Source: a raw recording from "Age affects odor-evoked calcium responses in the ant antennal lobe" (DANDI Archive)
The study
The authors image calcium in the antennal lobe of living clonal raider ants (Ooceraea biroi) given general odorants, alarm pheromones or paraffin oil solvent. They compare ants about two weeks old (nurse-like) and two months old (forager-like). GCaMP6s, expressed in Orco-positive olfactory sensory neurons (ie1-DsRed, ObirOrco-QF2, 15xQUAS-GCaMP6s), reports calcium in their axons in the glomeruli.

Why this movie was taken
It is one of many recordings covering ages, odours and two concentrations (3% and 48%), not picked for what it shows. Here a 61-day-old worker gets 48% 4-methyl-3-heptanol, an alarm pheromone, triggered from 2.4 to 7.4 s. Right lobe; up is lateral, right is anterior, though the picture may be rotated or mirrored. Two-photon, 40 volumes 1.21 s apart (0 to 47.18 s). Top row: mean of 4 planes 25-70 µm deep; bottom: 4 planes 85-130 µm deep; other planes are missed. Left: fluorescence. Right: dF/F against the first 3 volumes (dark grey no change, brighter a rise, black a fall). Pixels 0.385 µm. Planes are aligned in x and y only: depth shifts can give flicker or mottling, and bleaching slow dimming; neither is corrected.

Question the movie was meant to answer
Does calcium change in the lobe around the odour, and if so where, when and for how long?

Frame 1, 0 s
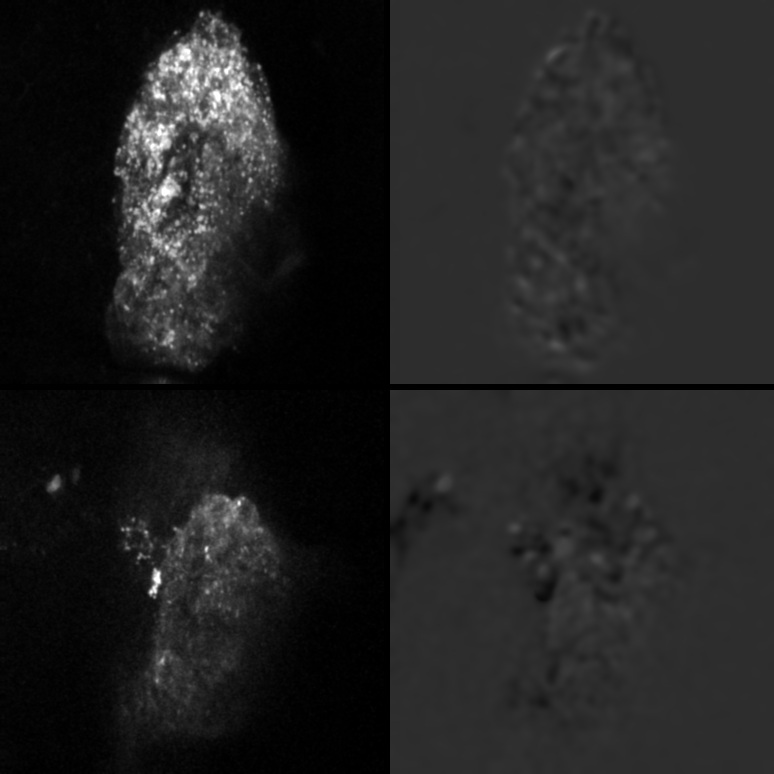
The olfactory sensory neurons of this 61-day-old, forager-like worker send axons from the antenna into the antennal lobe. There, axons sharing a receptor generally converge on one glomerulus and synapse onto projection neurons and local interneurons. Odorant binding opens receptor-Orco channels, the neurons spike, and calcium enters their terminals, so GCaMP6s here reports sensory input rather than the lobe's output. Clonal raider ants have about 500 glomeruli, and earlier work found that alarm pheromones activate only a few of them. The 4-methyl-3-heptanol pulse, starting at 2.4 s, therefore tests whether input rises locally or broadly, and how long it lasts.

The lobe is now at its pre-odour baseline. Resting GCaMP6s fills the superficial neuropil with dense puncta, probably axon terminals and varicosities, around a dimmer core that may hold fewer labelled axons. The deeper neuropil is fainter, partly because light is lost with depth. The intense cluster beside it could be labelled axons or autofluorescent tissue; resting brightness alone does not show activity. No glomerulus-sized region stands out in dF/F. This volume is part of its own reference, and the paired light and dark specks in the deep planes fit small tissue shifts better than firing.

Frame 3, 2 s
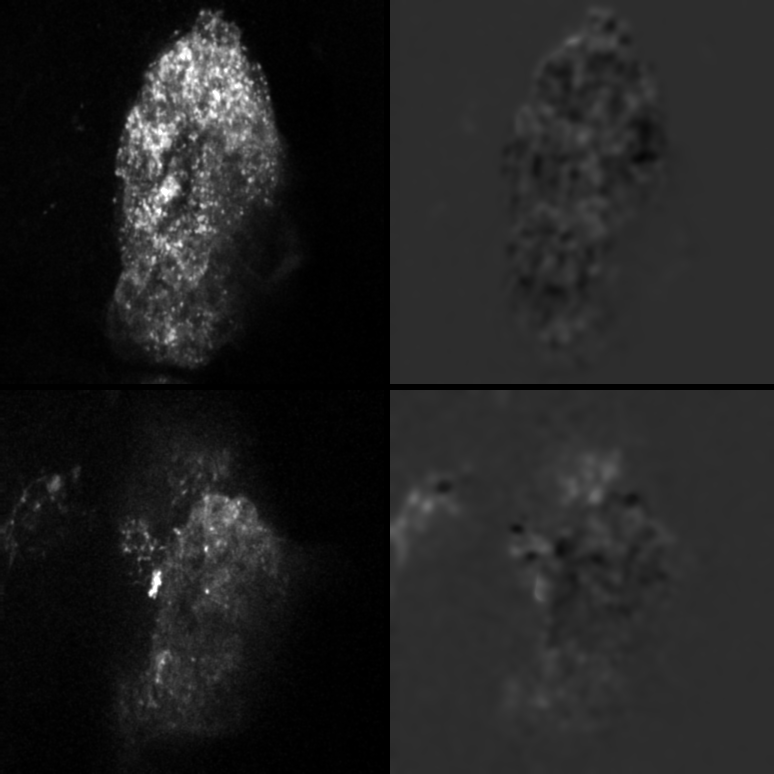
The brain probably shifted in depth during this volume, which begins at about the odour trigger, so there is no convincing sensory response yet. In the deep planes, fine puncta appear just beyond the nominally lateral end of the lobe, while a branching structure well outside it also comes into view. Olfactory terminals could brighten as calcium enters, but a structure outside the glomeruli appearing at the same moment, with mottled losses across the superficial neuropil, fits different tissue entering the imaged planes better. The ant may have moved its muscles or haemolymph pressure may have changed; neither is visible. Odour also needs time to reach the antenna, so a response this early would be surprising, though early input to the lateral puncta cannot be excluded.

The unpaired dark patches at 0 s now look less like a local shift then: this brighter volume is part of the reference, which made the same places look low earlier.

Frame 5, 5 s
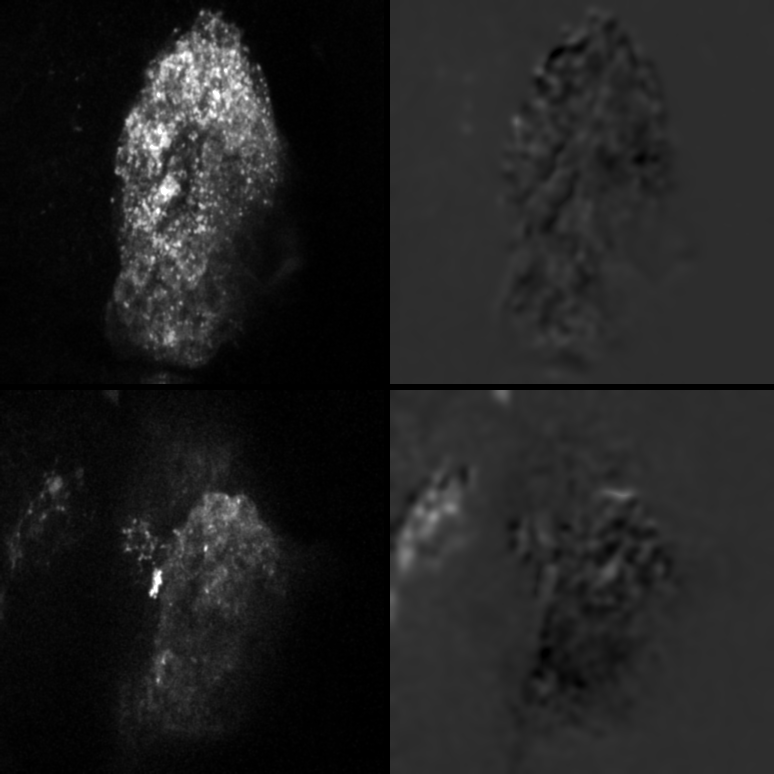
About halfway through the pheromone pulse, the sensory axons still show no convincing odour-evoked calcium rise, and the brain appears to have moved again. The puncta beyond the lateral end of the deep lobe persist at 4 s, then vanish within one volume while the odour is still on. Sensory neurons adapt, but GCaMP6s usually takes a second or more to lose even half its signal. This abrupt loss therefore better fits terminals leaving the imaged planes, weakening the possibility of early input left open at 2 s.

Other deep changes fit the same movement: a thin bright rim at the lobe's lateral edge, a small streak flanked by losses within it, and dimming toward its medial end. Presynaptic inhibition could lower terminal calcium, but cannot be separated from displacement here. The branching structure outside the lobe stays bright but shifts slightly, so it is probably not signalling odour. A response confined to a few glomeruli could still lie hidden in this mottling or in unsampled planes.

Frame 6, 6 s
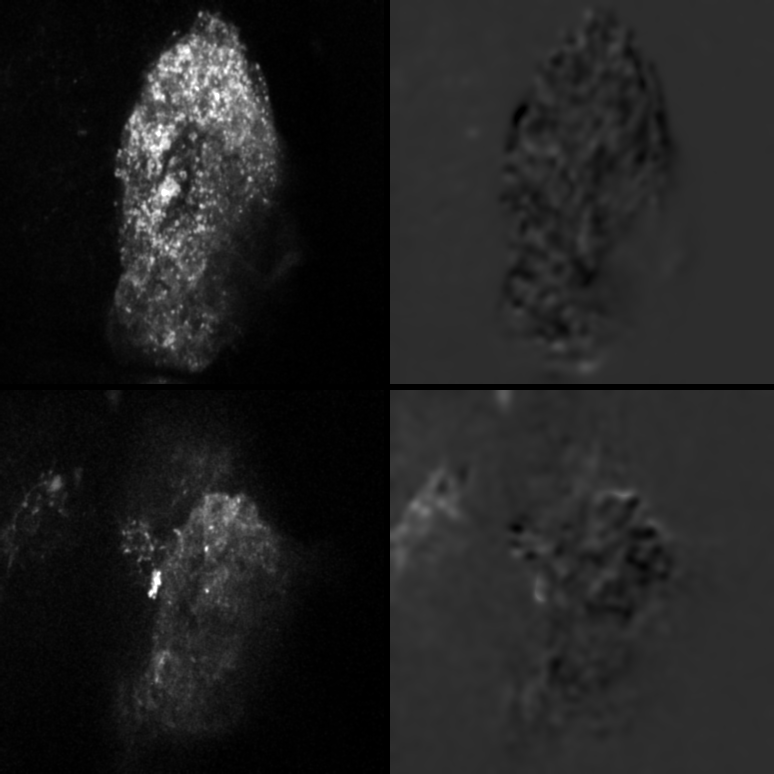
The sensory axons still show no recognisable odour response late in the pulse, as the brain apparently keeps moving and partly returns toward its earlier depth. In the deep lobe, the dimming toward the medial end largely lifts within one volume while losses become stronger along the anterior side. Presynaptic inhibition driven by the continuing odour would more likely persist in the same terminals than relocate this quickly, so that explanation for the 5 s dimming weakens. The small deep streak also fades, whereas a glomerulus receiving sustained input would probably stay bright as GCaMP6s accumulated signal.

The branching structure outside the lobe dims at the same time, though it remains above baseline, and the superficial lobe darkens along both flanks while thin bright bands appear at its medial end. Changes that follow tissue borders point to displacement. The lateral deep rim persists, but its thin, edge-hugging shape is unlike a filled glomerulus; weak, local input remains possible.

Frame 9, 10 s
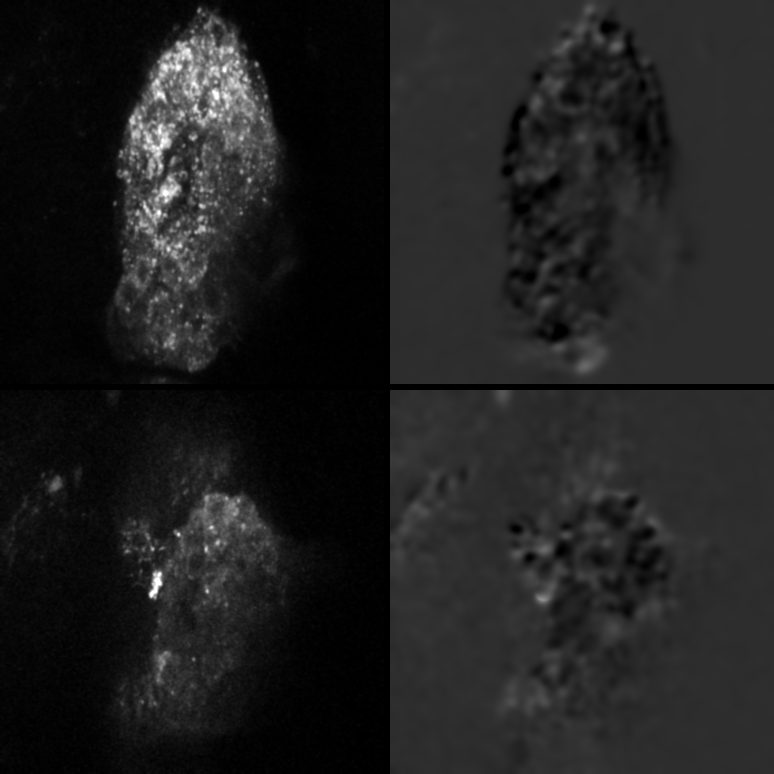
The sensory axons now probably begin to respond, in one small glomerulus-sized spot on the deep lobe's anterior side. From about 7 s, as the pulse ends, this spot brightens while the neuropil around it dims, standing about 22% above its surroundings at 7 s and 34% by 10 s. A fainter patch at the lobe's nearby anterior edge rises with it. In another recording of this ant given the same pheromone, a much stronger pair of rises appears at the matching places; given isopropanol, the ant shows none there. Axons converging on one or two glomeruli would produce such a local rise, with delay while odour reaches the antenna and calcium builds up.

The more obvious patch at the superficial lobe's medial end, compact by 7 s, is probably displaced tissue. It sits on the lobe's edge beside a strong loss, and a similar patch forms in this ant with isopropanol. The branching structure outside the lobe dims further while fibres near the medial, posterior edge brighten, so movement continues in the deep planes. No lobe-wide response is evident.

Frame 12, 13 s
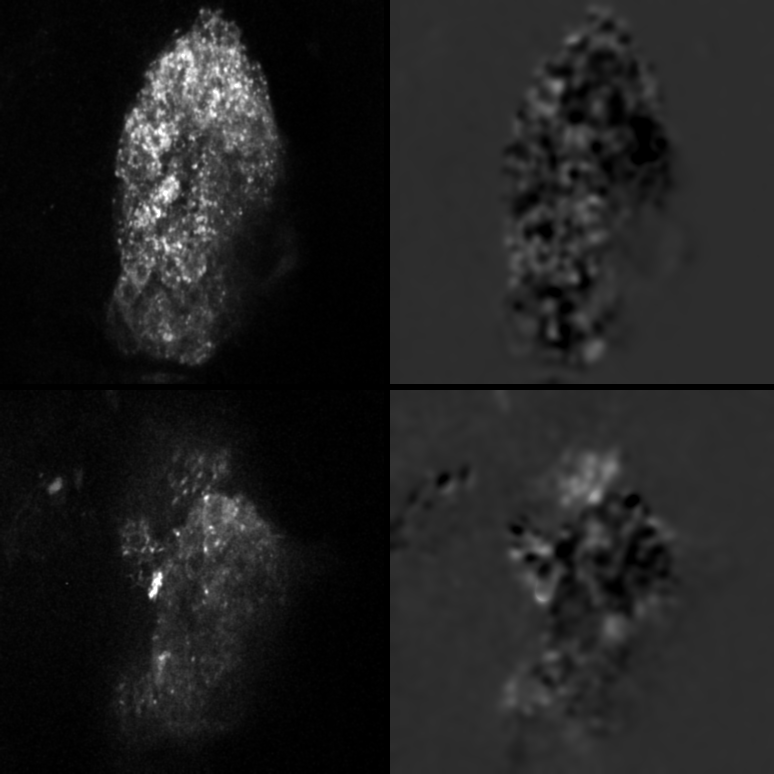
The probable responding glomerulus on the deep lobe's anterior side keeps its calcium signal almost 6 s after the pulse ended, while the brain moves abruptly just before 13 s. The spot stays about 30% above its surroundings at 11-12 s, then jumps to about 66% within one volume. That jump coincides with the movement, so part of it is probably the glomerulus moving closer to the imaged planes; its earlier, steadier rise does not need that explanation. Odour lingering on the antenna, or slow removal of calcium, could keep it bright.

Elsewhere the changes fit movement. The puncta beyond the deep lobe's lateral end are weak through 12 s, then sharpen into a bright cluster within one volume, the superficial mottling rearranges, and the deep posterior-medial fibres, faded at 11-12 s, brighten again. The branching structure outside the lobe now falls below baseline instead of rising with the puncta as at 2 s, so the tissue has probably tilted or shifted differently rather than simply returned. The superficial medial patch holds through 12 s, then shrinks as the lobe's edge retracts.

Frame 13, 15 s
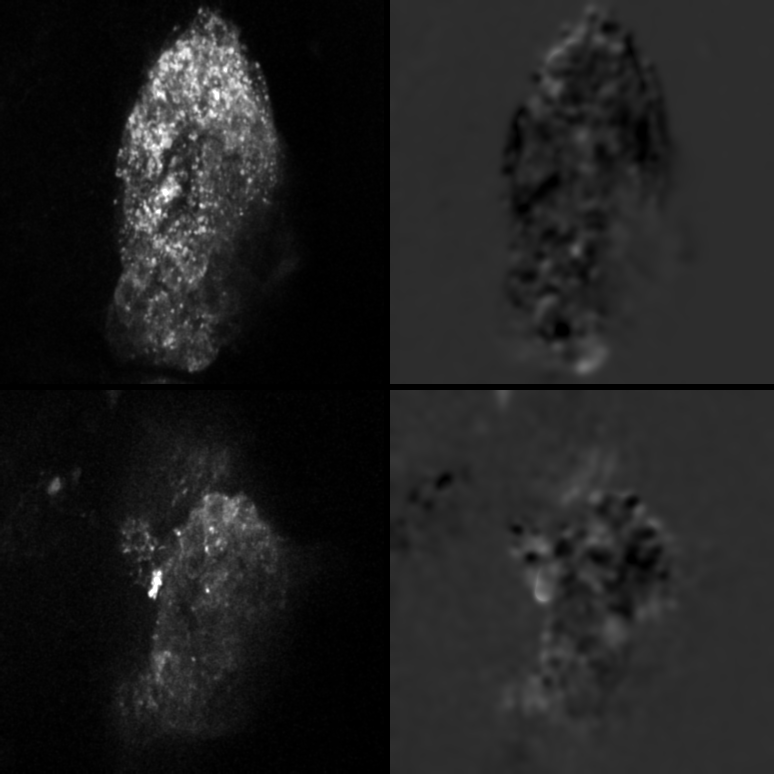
The brain probably moves part of the way back within about one volume, some 7 s after the pulse ended, and the probable responding glomerulus remains visible. On the deep anterior side, the small, rounded rise falls from its 13 s peak but stays in place, still about 43% brighter relative to its surroundings than before the odour. The fainter patch at the nearby anterior edge also remains. Terminals that had filled with calcium would hold their signal in this way, and the drop from the peak probably reflects the returning tissue.

The puncta beyond the deep lobe's lateral end behave differently: they lose most of their dF/F and now appear as faint streaks. GCaMP6s in terminals after a burst would usually fade more slowly, so the puncta more likely left the imaged planes. The deep posterior-medial fibres hold about the same brightness, so the two ends of the lobe did not move identically. Thin losses line both flanks of the superficial lobe, as expected if its outline shifted, and the superficial medial patch turns into a crescent as that edge extends again.

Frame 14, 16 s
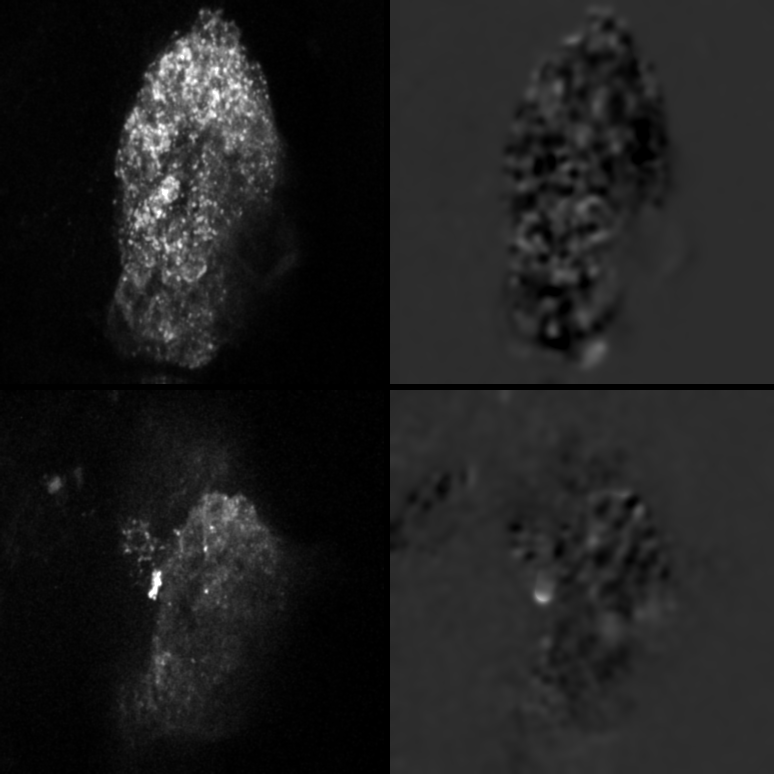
The probable responding glomerulus on the deep anterior side persists almost 9 s after the pulse ended, while the brain keeps moving in depth around it. Its rise weakens somewhat, to about 33% above its surroundings, but stays in place; the broad deep dimming in this volume lowers its plain dF/F as well. Sustained odour input or slow calcium clearance could explain the persistence.

In the superficial lobe, partial rings and arcs of higher dF/F, paired with losses, appear together across the medial half within one volume, and one rounded glomerular outline also sharpens in the fluorescence. In honeybees, sensory axons end mainly in a glomerulus's outer regions [PMC4148592]. If the same holds here, a depth shift would change each rim's apparent width and produce such arcs at many places at once, whereas odour input should be confined to particular glomeruli.

The deep terminals beyond the lateral end lose their remaining rise, and the posterior-medial fibres now fade abruptly, as expected if both left the imaged planes. The superficial medial patch shrinks again as the lobe's edge retracts slightly, still tracking anatomy.

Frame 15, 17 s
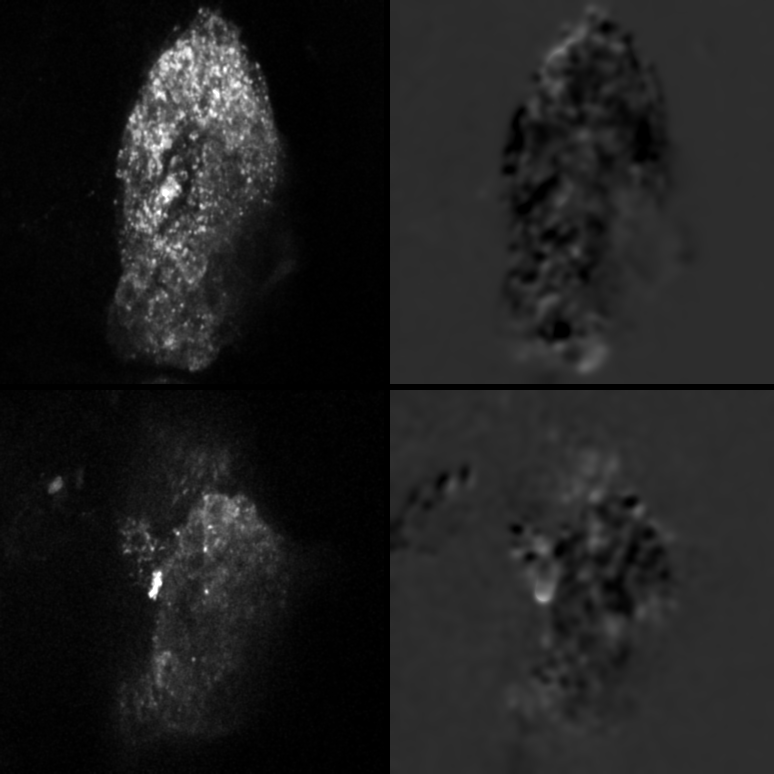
The brain probably shifts again in depth, about 10 s after the pulse ended, and the probable responding glomerulus again outlasts the change. On the deep anterior side its rise strengthens slightly, to about 45% above its surroundings, rather than fading like the arcs elsewhere. The patch at the lobe's anterior edge strengthens with it. Small gains and losses like these fit the same glomeruli moving nearer to or farther from the imaged planes while their calcium stays raised.

The arcs across the medial half of the superficial lobe are mostly gone within one volume. Terminals that had really filled with calcium should have kept more GCaMP6s signal, so this supports the earlier reading that glomerular rims were moving through the imaged planes. The axon-poor core now looks wider and darker, giving an oblique loss in dF/F, while a thin rise lines the lobe's posterior-lateral edge.

Diffuse puncta beyond the deep lateral end return at the same moment, and the superficial medial patch broadens into a crescent as the lobe's edge extends again. A second burst of input is possible but would not explain changes following several tissue borders.

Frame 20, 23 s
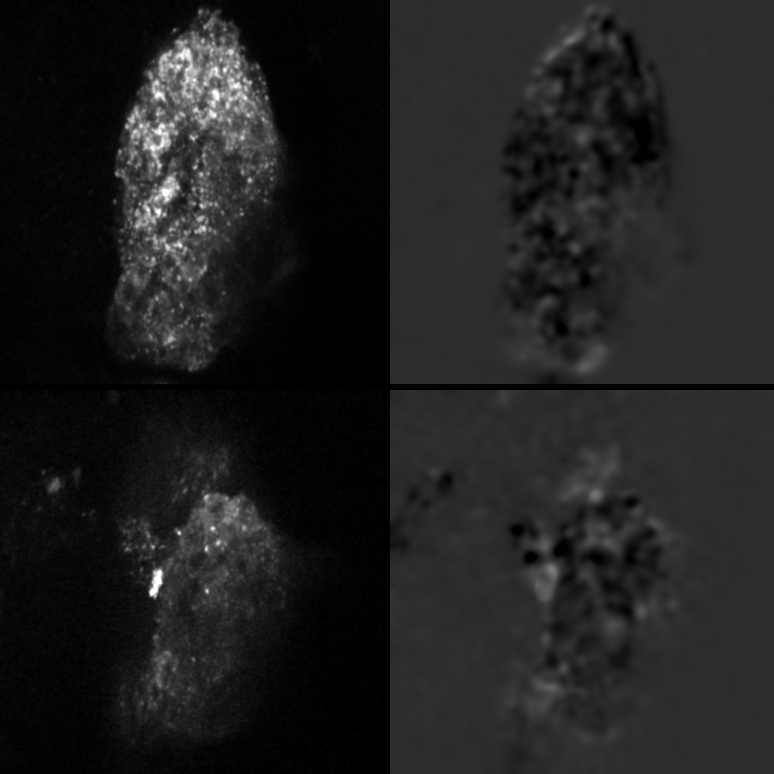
The probable responding glomerulus on the deep anterior side keeps a raised calcium signal 10 to 16 s after the pulse ended, while the brain jitters in depth around a displaced position. Its rise varies between about 32 and 48% above its surroundings but never disappears, and the patch at the anterior edge persists too. In flies, calcium in some sensory-axon glomeruli also stays raised after the odour ends [PMC5960692]; here odour lingering near the antenna could contribute.

The puncta beyond the deep lobe's lateral end behave quite differently. They nearly vanish at 18 s, return at 19 s, fade by 22 s and partly return by 23 s. Repeated sensory bursts could brighten them, but GCaMP6s usually decays too slowly for terminals to lose their signal within one volume. Pumping or muscle contractions might move the brain this way, though neither is visible.

The superficial core's oblique loss disappears by 18 s, so it reflected a brief shift. The medial crescent narrows slightly but shows little decay, consistent with a stable edge displacement. Widespread superficial losses persist; displacement or bleaching could mimic suppressed terminals.

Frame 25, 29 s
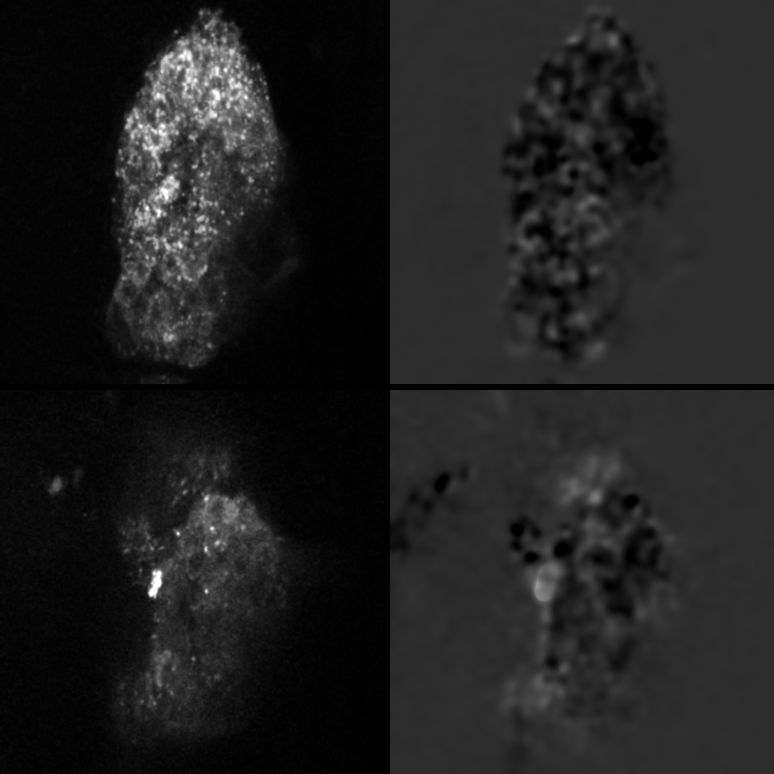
The probable responding glomerulus on the deep anterior side still stands out more than 21 s after the pulse ended, at about 35% above its surroundings, while the brain probably jerks in depth again between 28 and 29 s. Its plain dF/F is lower than at 13 s, partly because the neuropil around it has dimmed. The rise dips at 28 s and recovers at 29 s, so movement modulates it, but it remains at one fixed place.

The superficial medial crescent, by contrast, weakens from about 25 s and then breaks into small remnants at 29 s, when arcs and losses reappear across the medial half and the lobe's edge retracts. The same pairing occurred at 16 s, so the crescent now looks like a held tissue position rather than lingering odour input.

In the deep planes, the lateral puncta fade at 25 s and return at 27 and 29 s, continuing the jitter. The intense cluster beside the lobe, rising slowly since about 10 s, reaches roughly 30% dF/F while nearby puncta lie below baseline. Calcium in labelled axons could do this, but a very bright object shifting toward focus fits at least as well.

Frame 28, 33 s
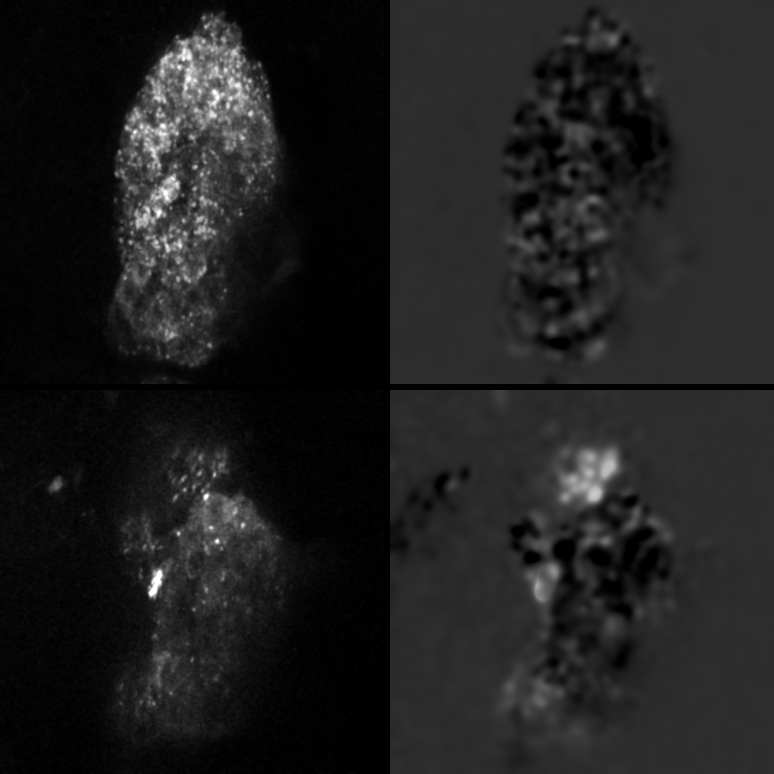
The brain probably continues to jitter in depth more than 25 s after the pulse ended, and the probable responding glomerulus on the deep anterior side remains raised throughout. It rises to about 48% above its surroundings at 30 s, dips to 36% at 31 s and reaches 52% at 33 s, following the puncta in direction but without losing its signal. A lasting calcium rise seen through a moving focus would look like this. The fainter anterior-edge patch, however, drops most of its rise by 31 s.

The puncta beyond the deep lobe's lateral end brighten at 30 s, dim by 31 s and sharpen into discrete bright spots at 33 s. The posterior-medial fibres, at the far end of the lobe, rise and fall with them. Synchronised spontaneous bursts could brighten both groups, but the fall within one volume again favours terminals moving through the imaged planes.

The intense cluster's dF/F rise is more concentrated at its rim at 30 s, when the puncta are bright, and fills in when they dim at 31 s, which also suits movement better than calcium. In the superficial lobe, the medial arcs soften, then at 33 s a curved loss follows the medial border.

